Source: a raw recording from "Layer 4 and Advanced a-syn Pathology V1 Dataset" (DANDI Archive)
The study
The authors injected alpha-synuclein preformed fibrils, which seed Lewy-like aggregates, into mouse primary visual cortex (V1) and imaged neuronal calcium there in living mice, in layer 4 at 3-6 months and in another line at an advanced stage.

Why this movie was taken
It is one of many runs collected to follow activity after injection. This is a spontaneous run, at 6 months, in a Scnn1a-Cre:GCaMP8s mouse; whether it received fibrils or was a control is not stated. Two-photon imaging shows GCaMP8s, mainly in layer 4 excitatory neurons; it brightens when they fire and does not label aggregates. Left: fluorescence, fixed contrast. Right: same field, rise above each pixel's 30th percentile in this clip, black 0% to white +110%; fine speckle is noise and embossed edges are tissue motion. Raw rate 10 Hz, 4 frames averaged, so 0.4 s per frame; 150 frames, 0-59.6 s, excerpted from raw frames 1349-1948 of 3000. Averaging blurs fast events. Frames were rigidly aligned (largest shift 5 px), downsized and smoothed; bleaching is uncorrected. Scale is not recorded; the view may be rotated or mirrored.

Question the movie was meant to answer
What spontaneous activity, if any, do the labelled V1 neurons show during this minute, and how is it distributed across cells and time?

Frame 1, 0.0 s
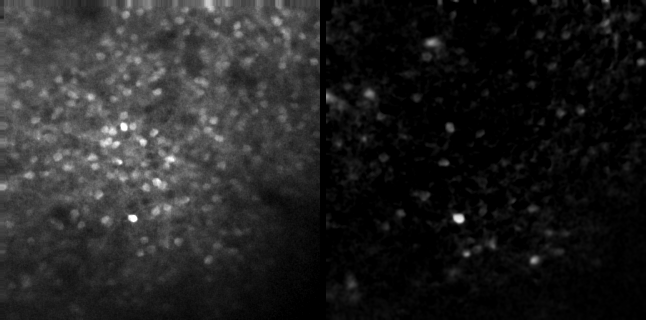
These are layer 4 excitatory neurons of mouse V1, the main cortical targets of visual input from the thalamus, which they pass on to other layers, largely layer 2/3. They also excite one another and are held in check by local inhibitory cells that are not labelled here. When one fires, calcium enters through voltage-gated channels, GCaMP8s binds it and brightens, and the signal fades as calcium is pumped out, so a soma's rise tracks its recent spiking. With no stimulus programmed, this run probes what the circuit does by itself. Alpha-synuclein seeding could alter that by disturbing synapses or excitability, but this animal's treatment is unknown.

At the start the population is sparsely active. Many round somata are visible, brightest in a central cluster, yet resting brightness also reflects expression level and focus, so it does not by itself mean firing. Measured against its own baseline, one neuron just below the cluster is strongly elevated, probably from a recent burst, and perhaps a dozen or so scattered cells are weakly raised, while most sit near baseline. The active cells lie among quiet neighbours, which argues against a field-wide synchronous event at this moment. Dark gaps between cells are probably blood vessels.

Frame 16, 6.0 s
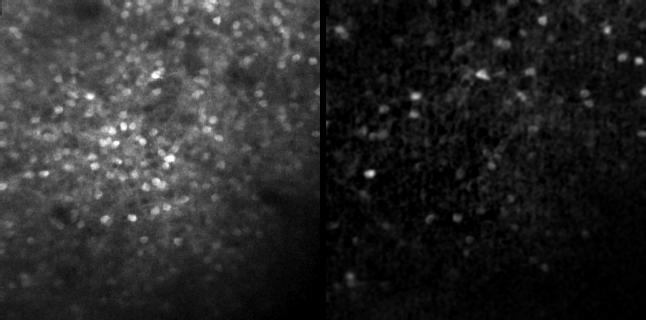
Activity first pauses across the whole field, then returns as a different small set of layer 4 neurons. From 1.6 to 2.8 s the diffuse signal between cells falls in every region, to about 19% below its usual level, and fewer somata stay raised. That diffuse signal probably comes mainly from neuropil, the dendrites and axons of many labelled cells, so a shared fall suggests that much of the local population went quiet together. The neuron below the cluster declines over about three seconds, and part of its sudden dimming at 1.6-2.0 s belongs to this field-wide drop.

A neuron to the left of the cluster strengthens through the pause, peaks near 4.8 s and is still bright at 6.0 s. GCaMP8s signals usually decay within about a second after brief firing, so it is probably spiking repeatedly. From about 4 s, more somata light up at staggered times, mostly in the upper half of the field. The diffuse signal dips again at 5.2 s and rises by 6.0 s, suggesting a shared rise in input, perhaps through arousal, which is not measured here. The strong somata still lie among quiet neighbours, so most cells have not fired together.

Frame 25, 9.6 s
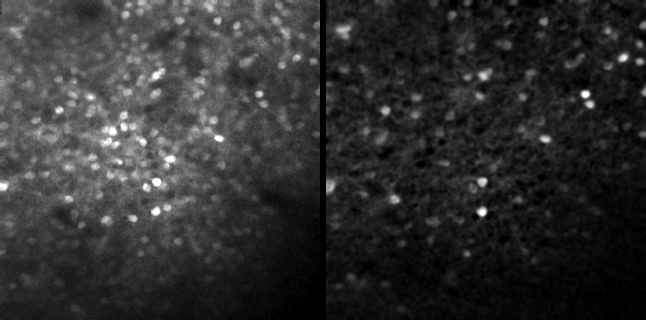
Firing shifts to a different subset of layer 4 neurons while overall activity stays raised. The neuron left of the cluster fades to a weak signal by 9.6 s, so its run of spiking has probably ended. A neuron below the cluster starts rising around 7.6-8.0 s and stays bright, and the one just above it follows from 8.8 s. A neuron at the far left edge climbs from about 7.6 s, and a soma to the lower left of the cluster jumps at 9.6 s. Two adjacent cells to the right also rise out of step: the lower is bright at 7.2 s, the upper dominates from 8.4 s. Such staggered onsets suggest that neighbours differ in their inputs or excitability, although shared drive could still raise the chance of firing in all of them.

The haze nearly vanishes at 7.2 s, while several somata stay raised, then builds across every part of the field to about 11% above its usual level by 9.6 s. Dark, soma-sized gaps within it suggest that neuropil is rising around quiet cells, probably as input fluctuates below many cells' spike threshold. The tissue holds its position through this rise, so a focus change is an unlikely main cause.

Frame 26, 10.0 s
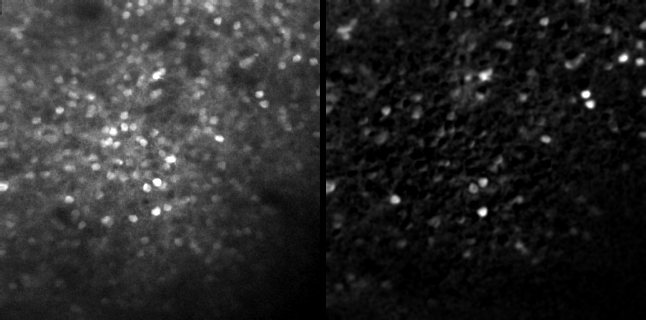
The same small group of layer 4 neurons stays active while the diffuse signal around them falls. The lower neuron below the cluster remains bright, so its calcium is still high and it is probably still spiking. The cell just above it dims no more than its surroundings do, so there is no sign that its own firing has changed, and the soma to the lower left of the cluster stays high after its recent jump. In the pair to the right, the lower cell brightens until it roughly matches the upper one. That change runs against the general fall, which favours renewed firing in this cell.

The haze drops by about 4-10% in every part of the field within one 0.4 s step, while paired bright and dark edges appear around many somata. The edges show a sideways displacement of a small fraction of a soma's width. A shift that small distorts the rims of cells, but it cannot darken whole regions at once. The fall is therefore better read as a shared decline in neuropil calcium, and it leaves the 9.6 s haze likely to be neuropil activity too.

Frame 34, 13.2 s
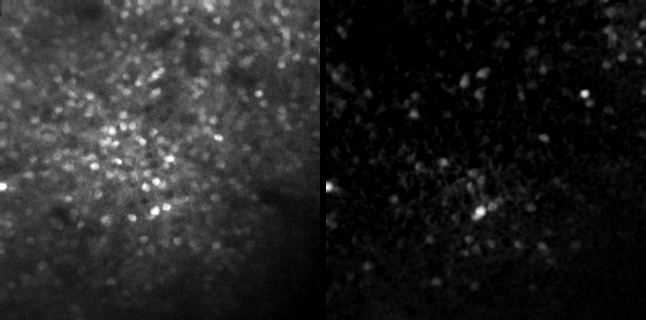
Activity narrows to fewer layer 4 neurons, and each keeps its own time course. The lower neuron below the cluster dims partly by 11.2-12.0 s, then brightens again at 12.8-13.2 s, so it probably resumes stronger spiking rather than firing steadily. The neuron above it fades, as does the soma to the lower left. In the pair to the right, the lower cell drops by 11.2 s while its neighbour stays high throughout, and a neuron at the far left edge remains raised. That two touching neighbours diverge over seconds favours separate firing, because tissue movement should affect both similarly.

A cell to the upper left of the cluster brightens at 12.8 s and dims by 13.2 s, probably after a brief burst. The haze returns weakly at 11.6-12.0 s and clears from most of the upper field by 13.2 s. Shared input may be waning, but somata also shift slightly at 13.2 s, and a new set of faint cells appears in the lower field, so a change of focus could contribute.

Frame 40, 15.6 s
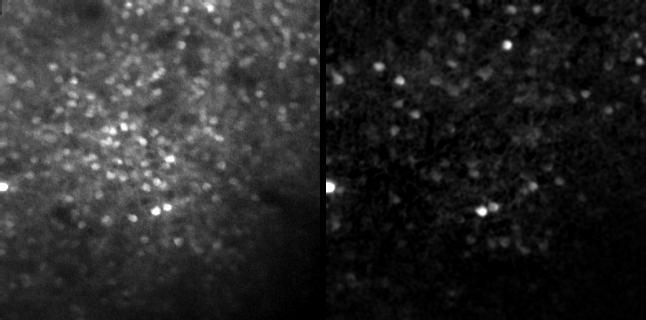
Firing in layer 4 passes to newly recruited neurons while a few cells carry on. To the upper left of the cluster, one neuron brightens at 14.0 s and stays raised, and another above it climbs from 14.8 s. Near the upper edge a third rises at 15.2 s and is among the brightest by 15.6 s, so it has probably just fired a burst. Meanwhile the long-active upper cell of the right-hand pair fades to a weak signal, suggesting that its sustained spiking has ended.

The lower neuron below the cluster dims until about 14.4 s, then rebounds by 15.6 s, repeating its earlier dip and recovery. It probably fires in bouts a few seconds apart. The neuron at the far left edge stays bright throughout, consistent with persistent firing.

Streaky edges at 14.4-15.2 s indicate tissue movement, but these compact somata change on different schedules, which favours separate firing. Weak haze returns to the upper field at 15.6 s; neuropil input or a focus shift could explain it.

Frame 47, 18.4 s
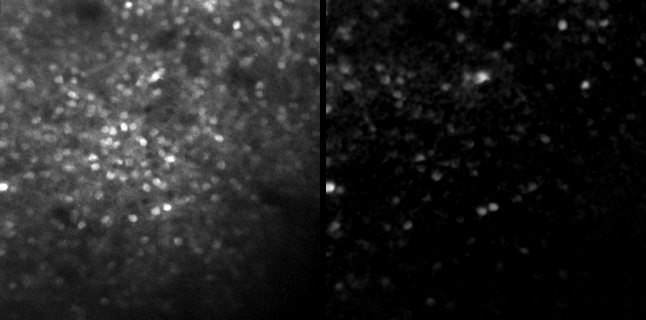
Activity in layer 4 moves on again, as several neurons end their firing and others start at staggered times. The neuron near the upper edge fades from 16.4 s and is weak by 16.8 s, consistent with a brief burst. Below the cluster, the neuron just above the bout-firing one brightens at 16.4 s, and the two then decline together by 17.6 s. Their overlap may reflect shared input, but they rose at different times. The far-left neuron dims yet stays raised.

New cells take over: one at the top edge peaks around 16.4-16.8 s, one to the upper right from 16.8 s, and the upper member of a touching pair on the right is bright by 17.6 s. Above the cluster, a soma brightens through 18.4 s with a local halo, probably from continued spiking plus its own processes, nearby neuropil or an out-of-focus neighbour.

The wider haze clears from most of the field by 18.4 s, so shared input may have waned, though tissue movement or a focus change could contribute.

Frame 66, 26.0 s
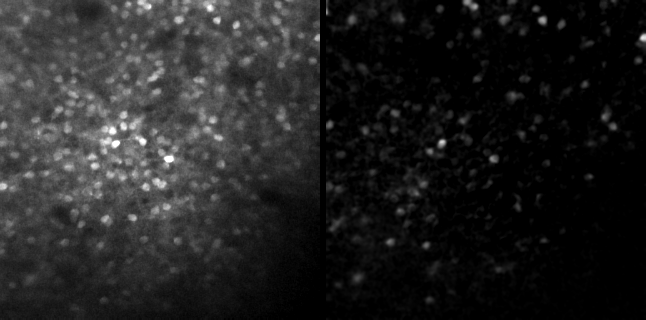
Two prolonged bouts of firing in layer 4 end, and other neurons take over. The neuron above the cluster stays bright through 22.4 s, then fades by 23.6 s and is weak by 24.8 s, so several seconds of probable repeated spiking have stopped. The far-left neuron declines from about 20.8 s and is weak by 23.6 s. Two cells near the upper edge then stay raised to 26.0 s, and by 24.8 s a neuron at the upper right edge and one inside the cluster are strongly active. The cluster cell's neighbour rises more weakly alongside it, perhaps through shared input or recurrent excitation, although its closeness also allows signal spillover.

The diffuse signal drops sharply at 19.2 s and again at 22.0-22.4 s, by roughly a tenth, and returns in between. Many cells show similarly oriented edges in some of these frames, so the tissue moves slightly, but the quiet cells keep their pattern and sharpness. Such small displacement cannot dim most of the field, so these dips probably reflect shared lulls in neuropil activity.

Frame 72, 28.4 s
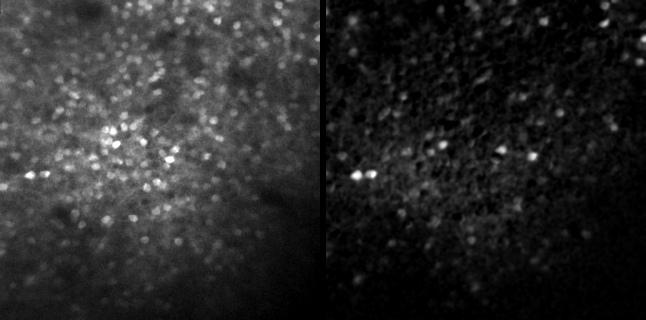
Firing in layer 4 shifts from a cluster neuron to newly active cells, including two close neighbours that start one after the other. The cluster neuron strengthens by 26.4 s, stays bright to 27.6 s, then dims partly, so its spiking has probably eased. A thin process beside it at 26.4-26.8 s may be its dendrite carrying calcium, although a slight focus change could also reveal it.

Toward the left edge, one neuron rises at 27.6 s and is strong by 28.0 s; its neighbour joins clearly only at 28.4 s. Direct synaptic excitation takes milliseconds, so this lag fits shared input reaching threshold at different times, or build-up through recurrent circuits, better than a single relay. Right of the cluster, one soma brightens as its touching neighbour fades, and another farther right is strong by 28.4 s.

The haze almost vanishes at 27.2 s, a field-wide dip of nearly 10%, and returns by 28.4 s most strongly through the middle of the field and around the left-edge pair. Embossed edges at 28.4 s show slight displacement, but this cannot by itself change the brightness of whole regions. A shared rise in neuropil activity, accompanying the new firing, is the better reading.

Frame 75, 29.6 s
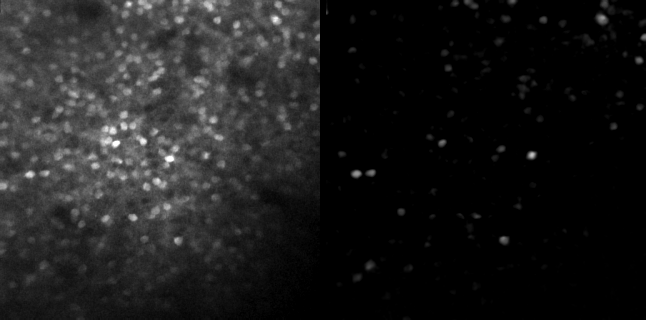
A pause begins to sweep the whole layer 4 field just after two more neurons brighten. At 29.6 s the diffuse signal is 10-20% below its 28.8 s level in every region, from the crowded cluster to the sparse margins. Quiet cells keep their positions and sharpness through the fall, so a focus change does not explain it. Many dendrites and axons probably lost calcium together as shared activity lapsed.

In the lower field, a soma that was already visible but near baseline brightens abruptly at 29.2 s, probably from a brief burst. Near the upper right, a cell body partly raised since 28.0 s brightens more fully at 29.2 s and stays visible at 29.6 s against the general fall. They lie far apart, so their shared timing could reflect common input or chance.

Both left-edge neighbours begin to fade at 29.2 s, and after allowing for the falling surroundings the later starter declines faster, so their firing is probably easing at different rates. The soma right of the cluster fades from 28.8 s, which suggests its own burst is ending, while the one farther right remains strong.

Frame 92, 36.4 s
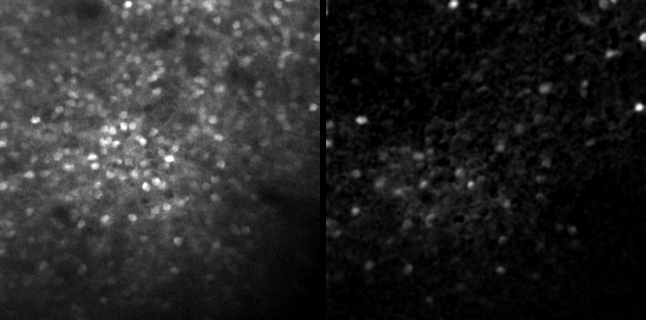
The field-wide pause deepens, and layer 4 then recovers through several separate neurons, some firing in long bouts and others briefly. At 30.4 s the diffuse signal is at its lowest of this interval, about 15% below its usual level, and hardly any soma stands out. Diffuse and somatic signals sink together, which fits a true lull in local spiking. Both recover by about 31.2 s, although weaker dips follow.

A neuron at the top edge is strongly raised from 31.2 s and still bright at 36.4 s, probably from repeated spiking, while its neighbour fades by 34.0 s. In the left-edge pair, one cell is bright again at 32.8-34.0 s while its partner stays much weaker, which favours separate firing. Another left-side neuron rises by 32.8 s, sinks by 35.2 s and is bright again at 36.4 s, consistent with two bouts. Right of the cluster, the long-active outer soma fades as a nearer one peaks around 32.8 s. A cell below them is bright at 35.2 s but weak at 36.4 s. At the right edge, another neuron becomes strongly active at 36.0 s.

By 36.4 s, haze and several weakly raised somata gather at the lower left of the cluster, possibly local neuropil input.

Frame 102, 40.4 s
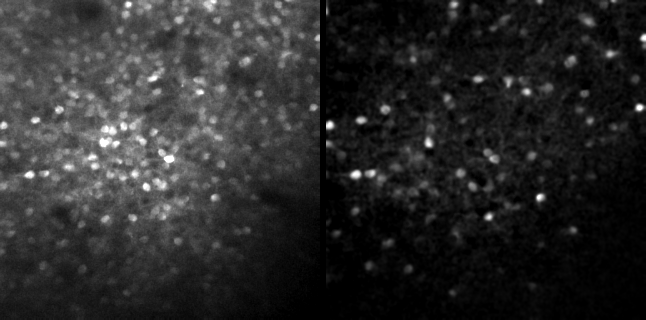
Layer 4 becomes more active through staggered recruitment: by 40.4 s many more somata are strongly raised than at 36.4 s, spread across the upper and middle field. A neuron below the cluster leads, bright by 37.2 s and again at 39.6 s, then about half as strong by 40.4 s, which suggests three to four seconds of firing. A cell to the upper right of the cluster follows at 38.4 s, while another near the cluster and one in the lower field rise only briefly at that time.

More cells join from 39.2 s. One to the lower right of the cluster and a cluster neuron, bright at 39.6 s, stay high. Of two neighbours toward the left edge, one strengthens ahead of the other and both are strong by 40.4 s. Onsets spread over some three seconds fit a rising shared drive or recurrent build-up better than one synchronous volley.

The diffuse signal climbs with them. It sinks about 5% below its usual level at 38.0 s, then reaches about 8% above it by 39.6 s, while the tissue holds still. Rising neuropil alongside more firing somata supports a shared increase in input or local recurrent activity, and a focus shift is an unlikely explanation.

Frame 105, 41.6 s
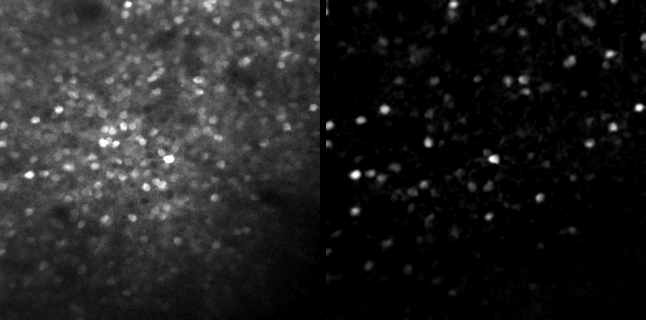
The recruitment of layer 4 neurons stops building: several cells from the last wave decline while a few others start or strengthen. The neuron to the lower right of the cluster and another below the cluster weaken steadily, as calcium is probably cleared faster than new spikes bring it in. Of the left-edge neighbours, one stays strong while its partner fades by 41.6 s, so their shared activity again ends unequally.

Right of the cluster, the lower cell of a touching pair climbs at each step and becomes one of the brightest as its neighbour dims. Above them, one cell in a small group rises from 40.8 s while the one beneath it fades. Toward the right edge, one soma appears at 41.2 s and another by 41.6 s. This turnover favours cell-specific firing over a uniform population drive.

The haze collapses at 41.6 s without the conspicuous embossed edges of earlier drops, so waning neuropil activity is plausible, though a small focus shift remains possible.

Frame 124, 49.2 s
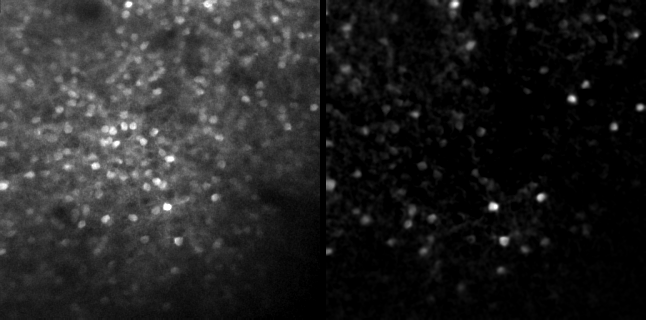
Layer 4 recruitment peaks and then collapses, leaving a sparser, partly new set of neurons. More cells are raised around 44 s than at any earlier moment, roughly one visible soma in eight, and by 47.2 s their number has fallen to about a third of that. The strong left-edge neuron stays bright through 45.6 s and is weak by 48.0 s, while the lower cell of the touching pair right of the cluster dims after 45.2 s and is near baseline by 49.2 s. A soma to the lower right strengthens as they fade, peaking near 48.4 s, and a right-edge neuron active since 36 s stays raised throughout. The decline is therefore neither a complete turnover nor a general loss of signal.

Below the cluster, a neuron rises at 48.0 s and dominates by 49.2 s, when another in the lower field and one toward the upper right are also strong. Thin processes flank the first of these, probably its dendrites carrying calcium from spiking, though a focus change could expose them.

Diffuse signal returns at 42.8-44.0 s without conspicuous edges, so neuropil activity is plausible, and nearly vanishes by 46.8 s. Its patchier return at 48.0 s has streaky edges, which points to some tissue movement.

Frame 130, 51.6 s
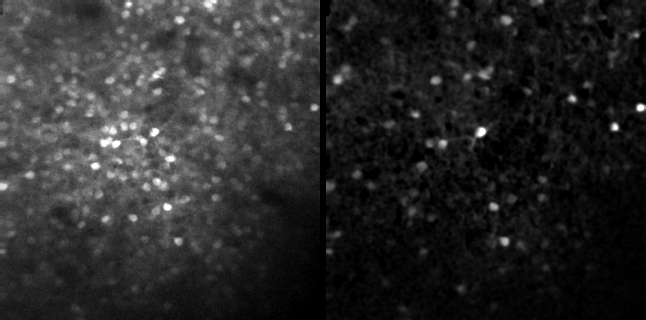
Layer 4 firing moves from the lower field into the central cluster, with staggered recruitment. The dominant neuron below the cluster weakens from about 50.4 s, while the one in the lower field peaks around 49.6-50.0 s and then declines, so their spiking has probably eased. Within the cluster, one neuron brightens at 50.4 s and its close neighbour follows more weakly. A cell at the cluster's right side is only faint at 50.8 s, then climbs to become one of the brightest by 51.6 s, probably through a burst.

Thin processes emerge from this last soma as it brightens, probably dendrites sharing its calcium rise, though a focus change could help expose them. Above the cluster and toward the left edge, further somata rise by 51.2-51.6 s, while a right-edge neuron stays strong throughout.

Streaky edges at 50.4 and 51.2 s show tissue movement, so the weak haze at 51.6 s, with soma-sized gaps, cannot be assigned to neuropil input alone.

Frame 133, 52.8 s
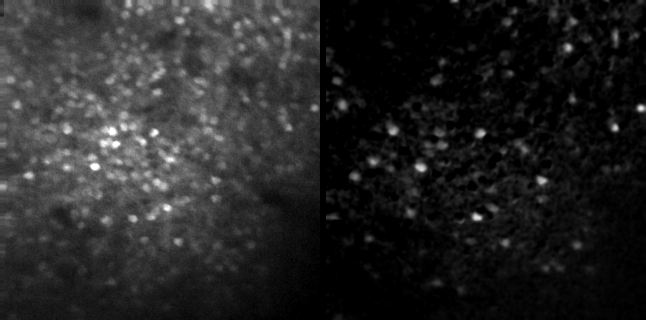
Layer 4 firing spreads from the central cluster to surrounding neurons with staggered onsets. The soma at the cluster's right side stays bright through 52.4 s and has dimmed by 52.8 s, so its burst is probably ending. Its processes are lost by 52.0 s while the soma stays bright. Thin dendrites can clear calcium faster than a soma, but movement could also take them out of focus.

At the cluster's lower left, a neuron jumps from weak to strong at 52.0 s and peaks around 52.4 s, consistent with a burst. Below the cluster, one soma emerges at 52.0 s and is strong by 52.4 s as its close neighbour fades; these opposite changes favour separate firing. A right-edge neuron stays bright throughout, probably from sustained spiking.

Embossed haze at 52.0 s gives way to an almost signal-free upper left by 52.8 s, with somata blurred or stretched. Uneven tissue movement is likely, so the cells newly bright left of the cluster at 52.8 s are less certain evidence of firing.

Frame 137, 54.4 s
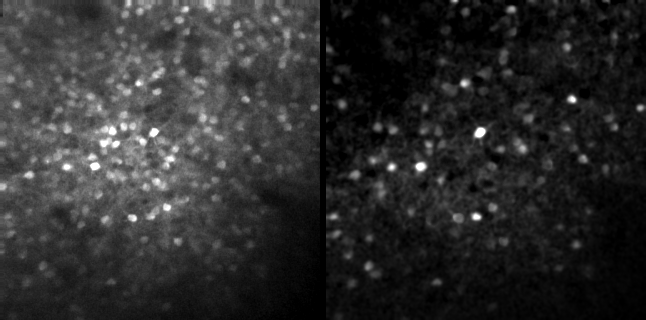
Layer 4 activity rebuilds, led by the neuron at the cluster's right side. It is dim at 53.2 s, brightens at 53.6 s and is the strongest cell by 54.0-54.4 s, so it is probably firing a new, intense burst. My earlier reading that its burst was ending at 52.8 s was too firm, because displacement may have deepened that dip. Thin processes again extend from this soma as it brightens, which supports their being its dendrites filling with calcium, although sharper focus also helps reveal them.

To its left, one neuron is strong by 53.6 s, and the cluster's lower-left cell recovers from 54.0 s. A neuron above the cluster and one to the upper right also climb over 54.0-54.4 s, while the neuron right of the cluster fades and one below stays bright. These opposite courses favour separate firing, but the many gains within about a second also hint at a shared push.

Haze nearly vanishes at 53.2 s and returns by 54.4 s, more in the central and lower field than at the upper left. Tissue is displaced in these seconds, so refocusing may shape that unevenness. Rising neuropil activity is at least as likely for the overall rise, because similar swings occurred earlier while the tissue lay still.

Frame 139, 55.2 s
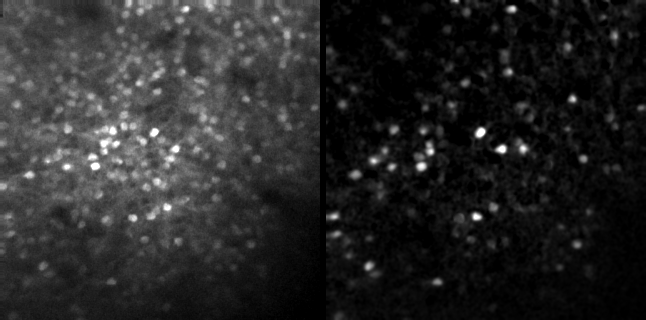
Layer 4 firing extends to neurons beside the one at the cluster's right side, which stays intensely active throughout. A neuron just to its lower right climbs from weak at 54.4 s to strong at 55.2 s, consistent with a building burst, and the next cell to the right strengthens more modestly by 55.2 s. Shared input or local recurrent excitation could link them, but this movie cannot show a connection.

In the cluster's left part, one soma brightens at 54.8 s and dims as the cell touching its lower side rises at 55.2 s. Nearby somata barely shift between those frames, so this is probably successive firing in two cells. The neuron above the cluster and one to the upper right fade, while the bright cell below persists.

The haze falls sharply by 55.2 s, after embossed edges at 54.8 s, so movement or focus change probably contributes. The brightest soma's processes become much fainter at 54.8 s while its body stays bright, so their visibility is a poor guide to spiking.

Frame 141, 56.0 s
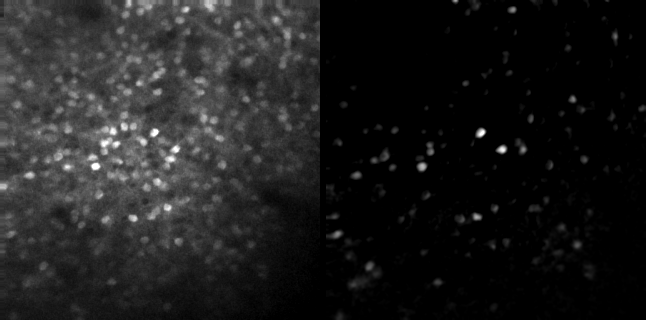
Layer 4 activity contracts as another field-wide lull sets in, and by 56.0 s only two neighbouring neurons at the cluster's right side are still strongly raised. The long-active one weakens only modestly and its lower-right neighbour loses a little, so both probably keep spiking or still hold much calcium from their bursts. The next cell to the right, which had only just strengthened, falls step by step to a modest level, as does the bright cell below the cluster. Both fall relative to their surroundings, so their own firing has probably eased. The neuron at the cluster's lower left declines less, while the cells farther left become weak.

The diffuse signal also drops by about 9-17% in every part of the field within 0.8 s, and fewer somata stand out. Some somata shrink to crescents, so the tissue is still shifting slightly. The pattern of quiet cells, however, is steadier than a second earlier and the loss is nearly even from top to bottom, which argues against a tilt in focus. A shared fall in population activity is the likelier cause, with the two bright neurons outlasting it.

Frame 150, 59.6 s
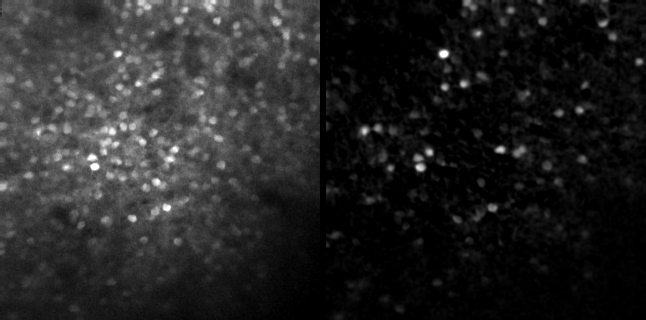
The lull bottoms out at 56.4 s, and layer 4 firing then rebuilds away from the long-active right-side neuron, mainly above and to the left. At 56.4 s the diffuse signal is about 16% below its usual level across the whole field, close to its lowest of the minute, and it recovers by about 57.6-58.0 s. The long-active right-side neuron fades steadily through this and is weak by 58.4 s. That is slower than GCaMP8s decay alone usually allows, so its spiking probably tapers off. Its lower-right neighbour stays bright through 58.4 s and then dims only partly, so the two follow separate courses.

The cluster's lower-left neuron sinks until 57.6 s, then strengthens by 59.2 s as two close neighbours rise, perhaps through shared input. A cell to their left does the opposite, peaking around 57.6-58.0 s. Well above the cluster, a neuron emerges at 58.4 s and dominates from 59.2 s, probably through a burst.

Embossed edges at 59.2 s show slight displacement, which limits the reading of faint cells. Across the minute, somatic activity remains sparse and staggered, while the diffuse signal swings together across the field. Neither reveals whether fibrils altered the circuit.

